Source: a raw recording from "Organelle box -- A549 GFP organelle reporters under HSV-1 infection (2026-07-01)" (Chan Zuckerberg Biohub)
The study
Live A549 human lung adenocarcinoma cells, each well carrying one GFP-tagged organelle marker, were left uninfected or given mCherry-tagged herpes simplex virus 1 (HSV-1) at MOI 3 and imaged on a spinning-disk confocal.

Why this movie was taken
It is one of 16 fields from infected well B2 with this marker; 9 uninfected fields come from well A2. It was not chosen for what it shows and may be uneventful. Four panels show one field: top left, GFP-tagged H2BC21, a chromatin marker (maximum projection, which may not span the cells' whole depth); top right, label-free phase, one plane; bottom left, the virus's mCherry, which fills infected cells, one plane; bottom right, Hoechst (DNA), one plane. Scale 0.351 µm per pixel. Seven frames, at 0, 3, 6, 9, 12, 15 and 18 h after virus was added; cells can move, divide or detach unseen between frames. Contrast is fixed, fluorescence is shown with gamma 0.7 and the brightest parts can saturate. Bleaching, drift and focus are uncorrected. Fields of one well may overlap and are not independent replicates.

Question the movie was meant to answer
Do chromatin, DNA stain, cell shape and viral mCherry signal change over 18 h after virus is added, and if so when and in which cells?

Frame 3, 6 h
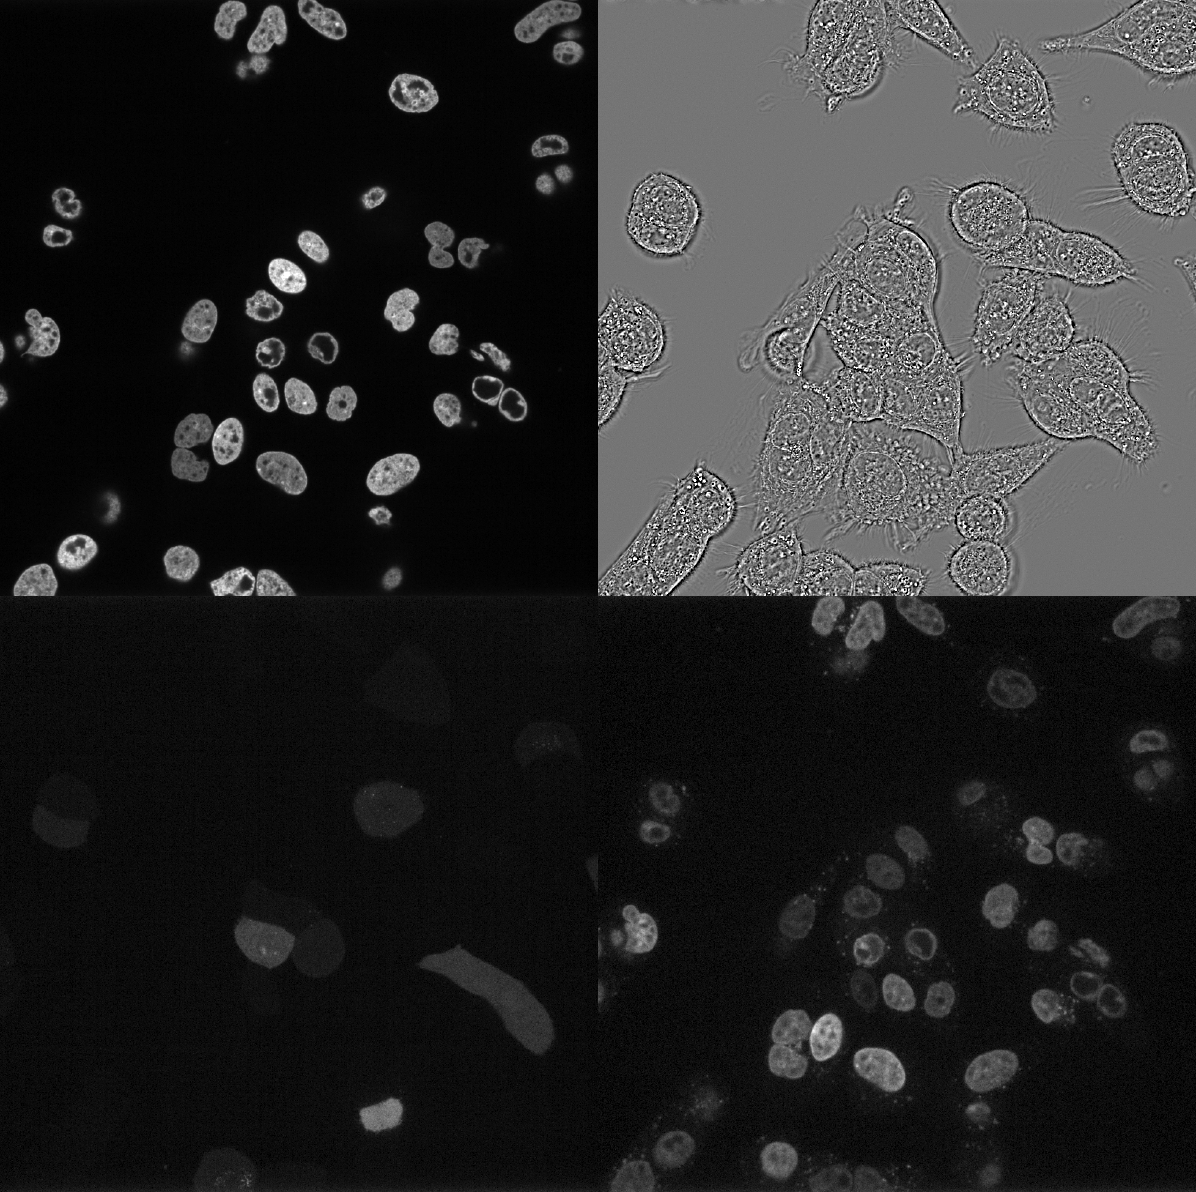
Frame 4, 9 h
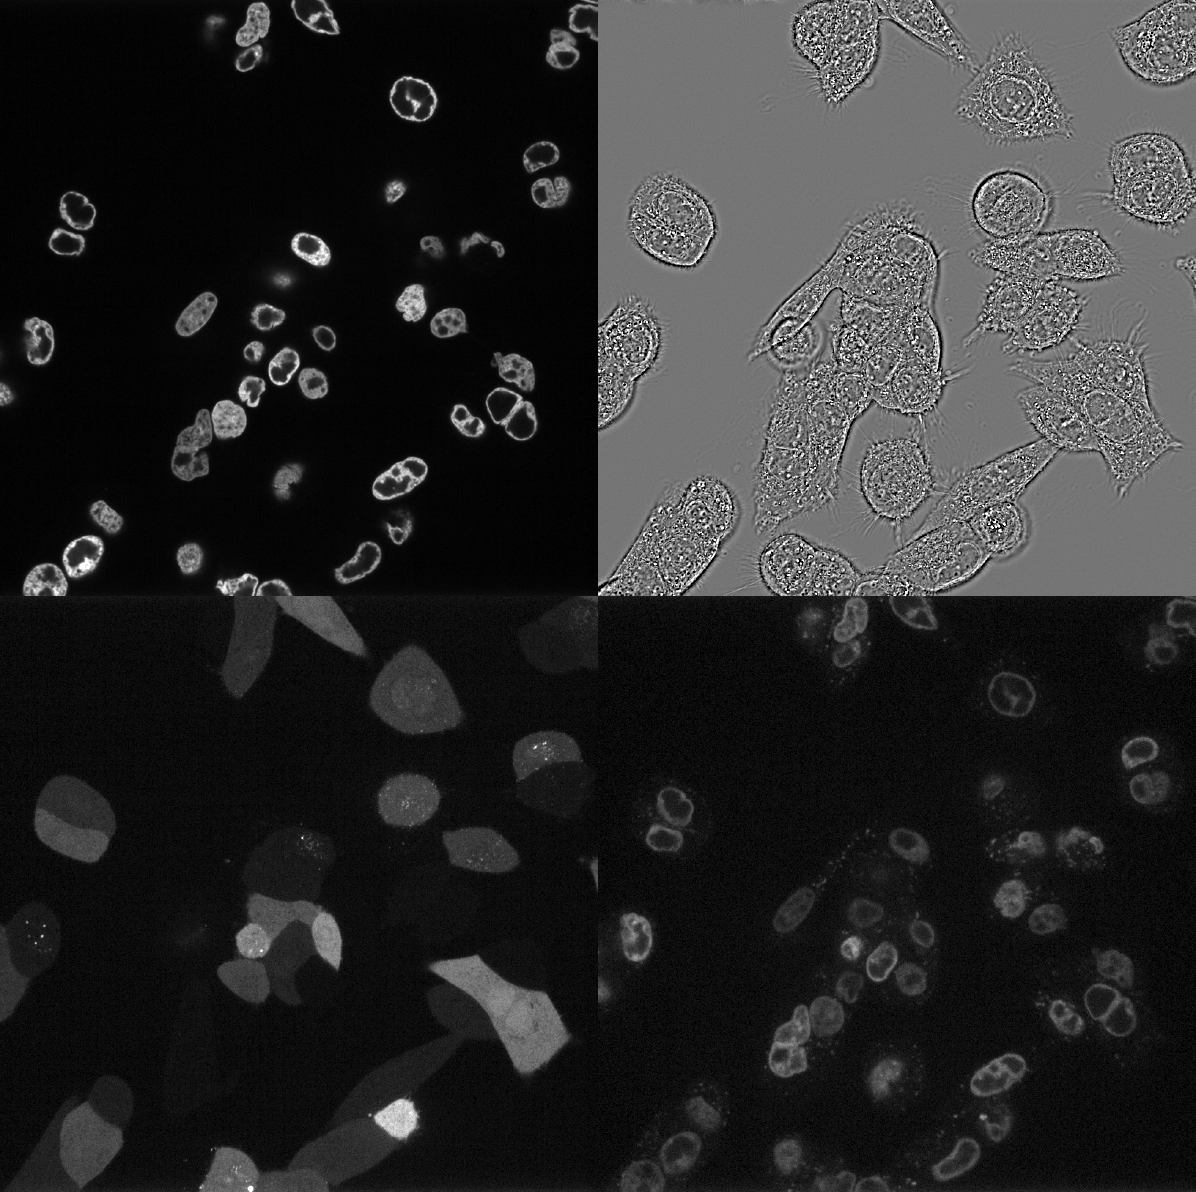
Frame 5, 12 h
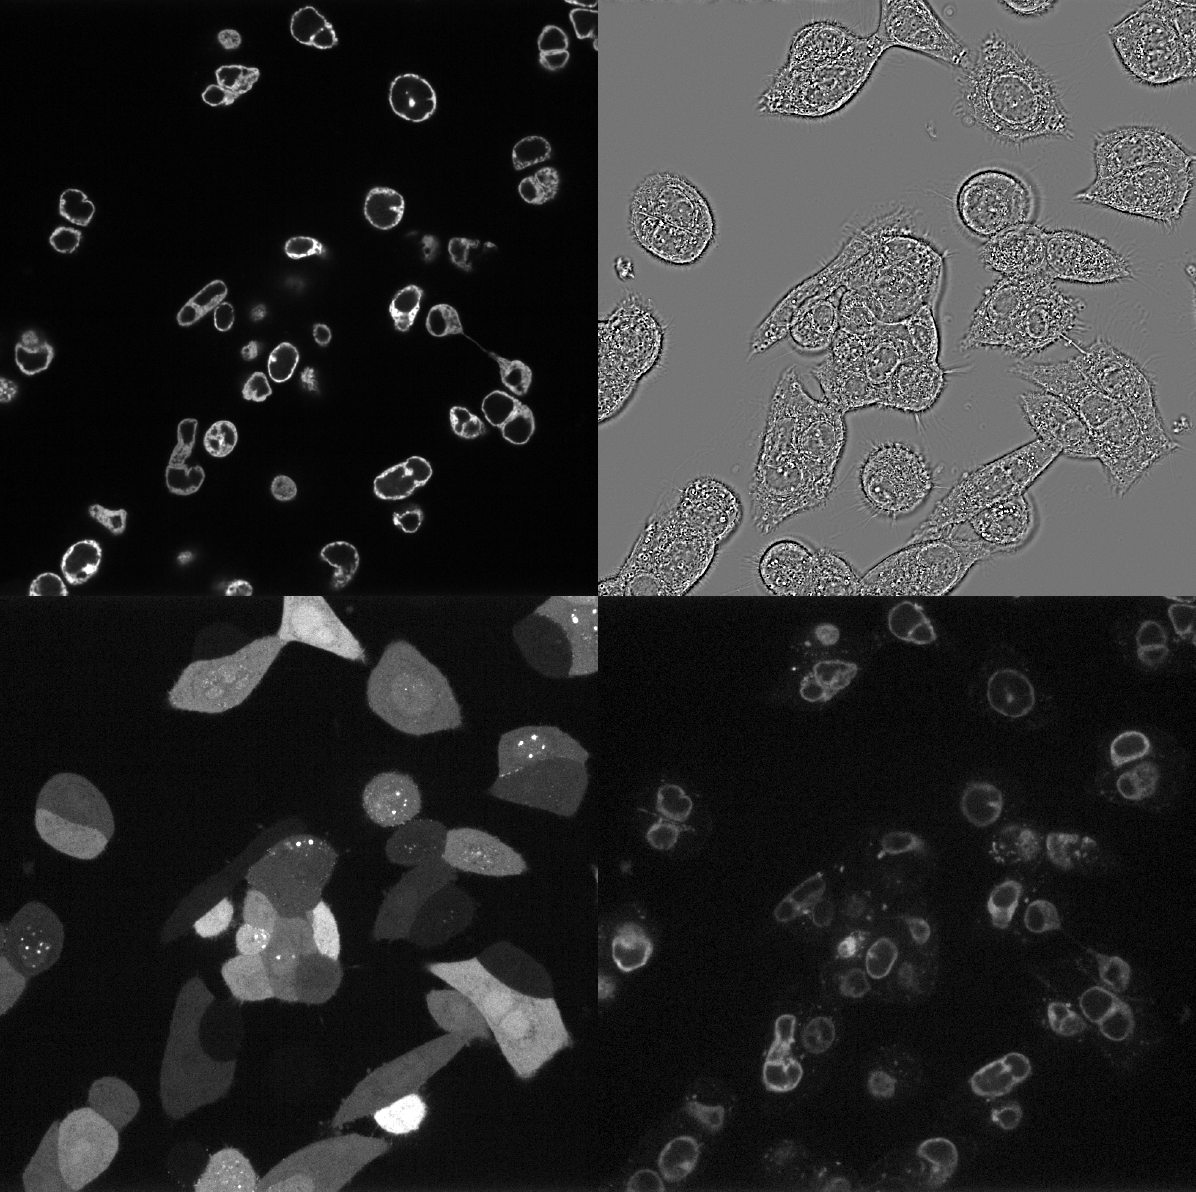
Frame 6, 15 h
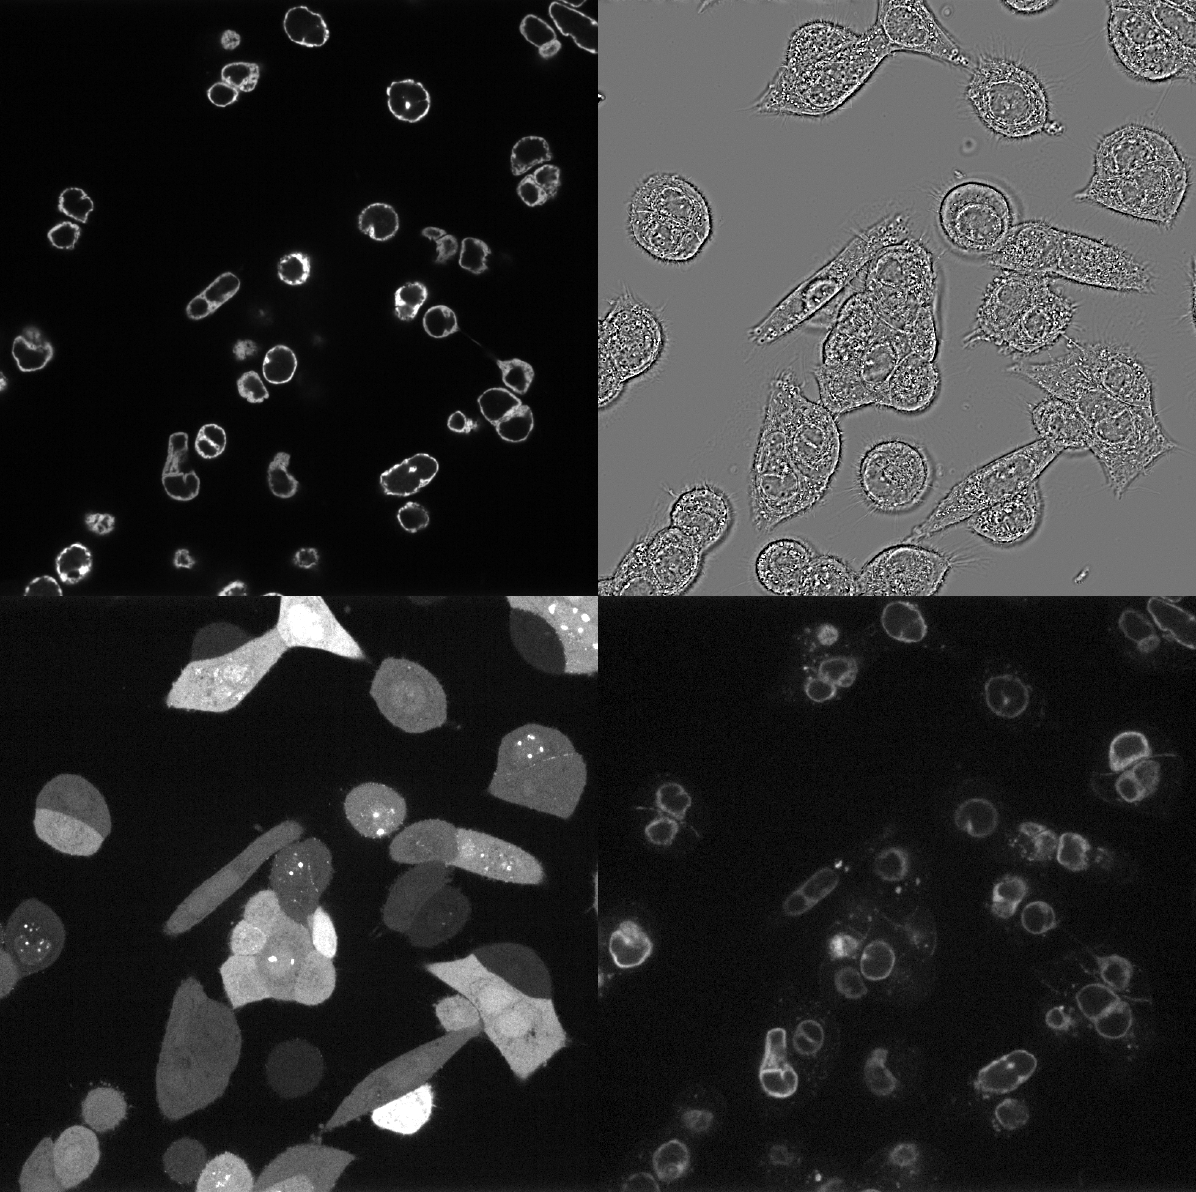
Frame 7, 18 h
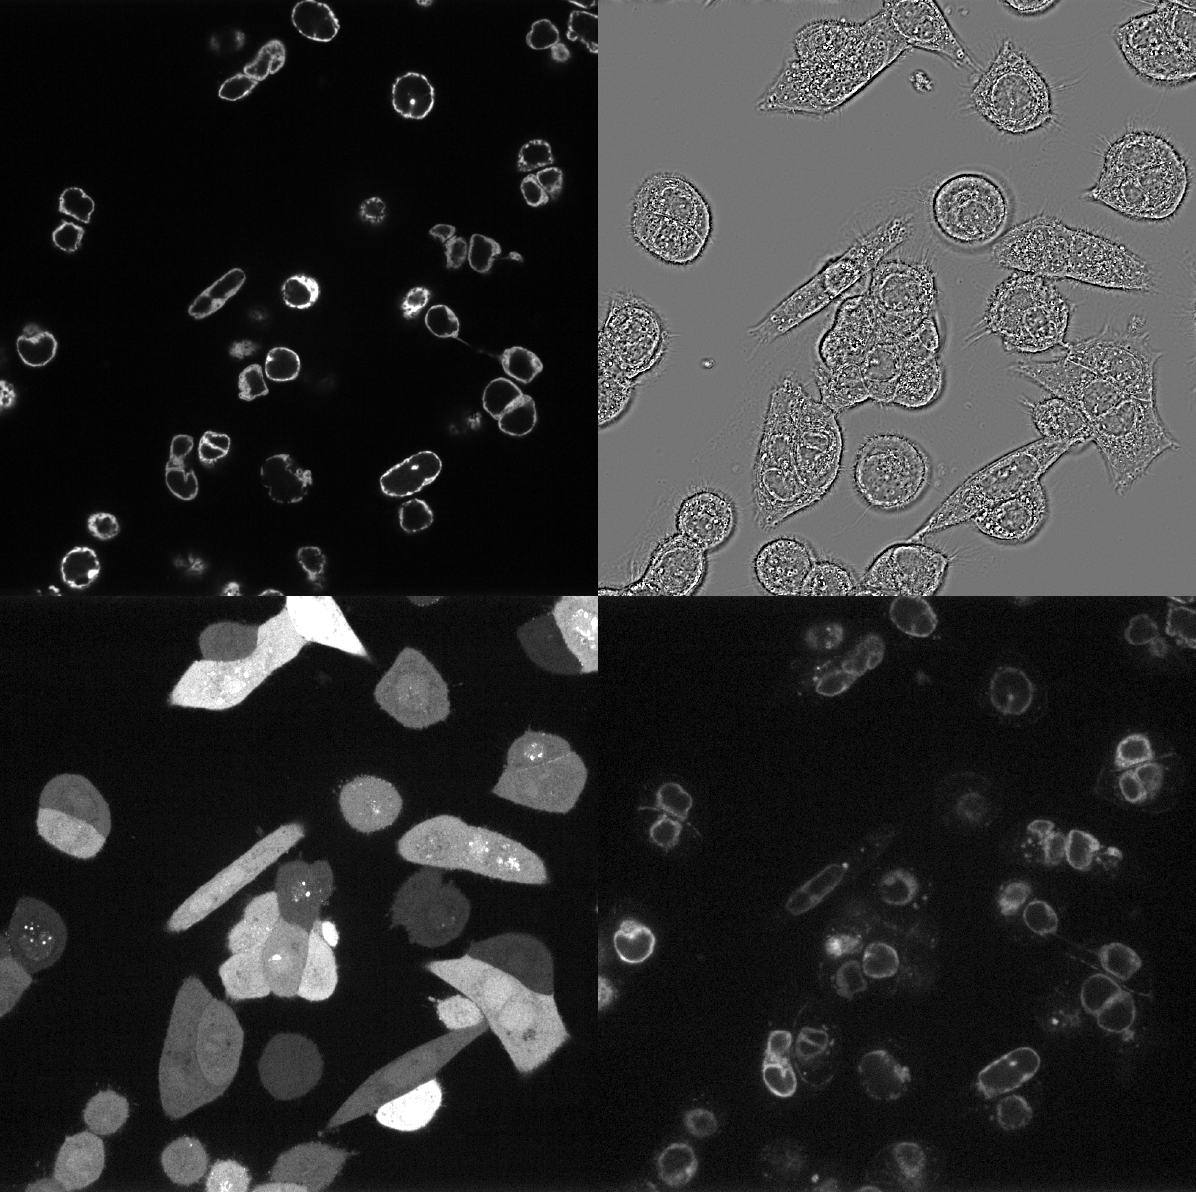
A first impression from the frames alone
Thin Hoechst-positive lines form along contacts between infected cells without matching H2B. Seen: Hoechst lines lie along borders of paired cells, faint at 9 h, clear by 12 h and stronger at 15-18 h. H2B shows no matching line, and the lines were not seen in two uninfected fields. They strengthen while nuclear Hoechst stays low, which argues against general staining. Known: HSV-1 can direct virions to cell junctions through gE/gI. Inference: the lines could be viral DNA in virions at junctions, released DNA, or dye held in a narrow cleft. Dye trapping is a strong alternative because retracted cells press tightly together, and a spinning disk may not resolve virions.

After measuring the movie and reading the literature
DNA-dye lines appear between herpes-infected cells
From about 12 hours after herpes simplex virus is added, thin lines that light up in the DNA-dye channel appear along about a quarter of the measured borders between touching infected cells, and these images cannot tell whether they are viral DNA or dye held in the membranes or the gap between cells.

First, what was not tested: no DNase, capsid stain, inhibitor or retracted-uninfected control is available, so the cause of these lines is unknown, and absence in uninfected cells rests mainly on looking.

In A549 cells infected with mCherry-tagged HSV-1, thin lines appear in the Hoechst channel along some borders between touching cells. They sit on the mCherry step between the two cells and have no H2B counterpart. At 18 h, 29 of 103 measured contact segments in four infected fields carry one, against 9 of 192 for traces moved sideways; at 9 h it is 5 of 37 against 3 of 63. So the lines become more common, but most contacts lack them. In the clearest pair one arm rises from 9 to 96 units while nuclear Hoechst stays flat; other arms fall slightly at 18 h. All fields are from one well.

Lines recur in three of three other infected fields and were not seen in two uninfected ones, including rounded and dividing cells. Two automatic comparisons with uninfected fields were not usable: one was swamped by puncta, the other missed visible lines.

The signal is concentrated at contacts: 71 of 302 contact segments against 13 of 565 free-edge segments. A faint outline on a few free edges suggests a surface component.

Evidence on cause is split. Lined segments carry mCherry puncta more often than unlined ones (26/66 against 29/199), as virus particles gathered there would give, but segments are not independent and the link weakens after 12 h. Against particles, Hoechst and mCherry do not track each other along contacts (median r 0.05, n = 23), the brightest line has no puncta, and none of seven lined segments in this movie at 18 h does. HSV-1 particles are known to gather at contacts (PMC10883806), without needing gE/gI in non-neuronal cells. Hoechst also fluoresces in lipid membranes (PMC7674423). I put dye in membranes or the cleft at 43% and virions or viral DNA at 40%: no real preference.

Could processing create it? Hoechst is one plane, so it is not a projection artefact; H2B is a maximum projection, which would add rather than hide a line within its depth. Size reduction and gamma make faint lines easier to see but would not place them on contacts late in infection. Focus and cell height can change how steep a contact looks, and frames are 3 h apart. No paper accompanies the record; searches found no earlier report.

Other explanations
A. Virus particles or viral DNA gathered at contacts, about 40%. For: timing; concentration at contacts; HSV-1 particles are known to gather there (PMC10883806); lined segments carry mCherry puncta more often than unlined ones, 26/66 versus 29/199 (odds ratio 3.8), strongest at 12 h (11/16 v 8/57), weaker at 15 h (7/21 v 12/68, p 0.14) and 18 h (8/29 v 9/74, p 0.08). Segments are not independent, bright or late cells may have both, and a relative threshold weakens it to 2.6. Against: along 23 Hoechst-positive contacts with puncta the two do not track locally (median r 0.05, shift null 0.00; 52% positive) and ridge strength barely relates to puncta (rho 0.14, p 0.07); 0/7 in the main movie at 18 h. Planes, reporter fusion and short segments limit these tests. B. Released host or other extracellular DNA, about 9%: no H2B signal argues against intact chromatin only. C. Optical geometry, about 4%: borders are visible in phase, but rounded uninfected cells lack the line. D. Bleed-through, about 4%: no GFP line; mCherry is a step, not a ridge, in the strongest pair; no relation to the brighter neighbour's mCherry (rho 0.10, p 0.10), though there is one to the dimmer one's (rho 0.31), as stage of infection could give.

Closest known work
Nearest: PMC10883806 (opened): live imaging of HSV-1 particles accumulating at cell periphery and cell-cell contacts from about 5 hpi. Same: place and growth with time. Differs: capsid and gM reporters, mostly Vero cells, no Hoechst line in the passages read; gE/gI/US9 were not required for clustering in non-neuronal cells, against the reader's gE/gI emphasis. Left as new: only the Hoechst-channel line. PMC7674423 (opened): Hoechst fluoresces in lipid membranes and adsorbs to their surfaces; bacteria and liposomes. PMC113978 (gE/gI sorts virions to epithelial junctions) and PMC3416353 (egress at specialised membrane sites): not available, known only from the reference list of PMC10883806. Searches in checks returned no report, by title and opening, of Hoechst lines at contacts of herpes-infected cells.

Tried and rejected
Ridge count outside nuclei: swamped by uninfected puncta, although injected lines were found. First contact/free-edge profiling: class contaminated; it gave no clear median ridge at contacts. A check: median contact ridge near zero in most frames, because most contacts lack a line. Matched nucleus-pair test: fails its positive control. Pairs P4 and P5 in a check: border tracing unreliable. Ring profiles: imprecise radii blur free edges, and most infected cells tested showed little or no outline. Two of six uninfected line scans lie on nuclear glow slopes. Infection-specific nuclear Hoechst fall: rejected.

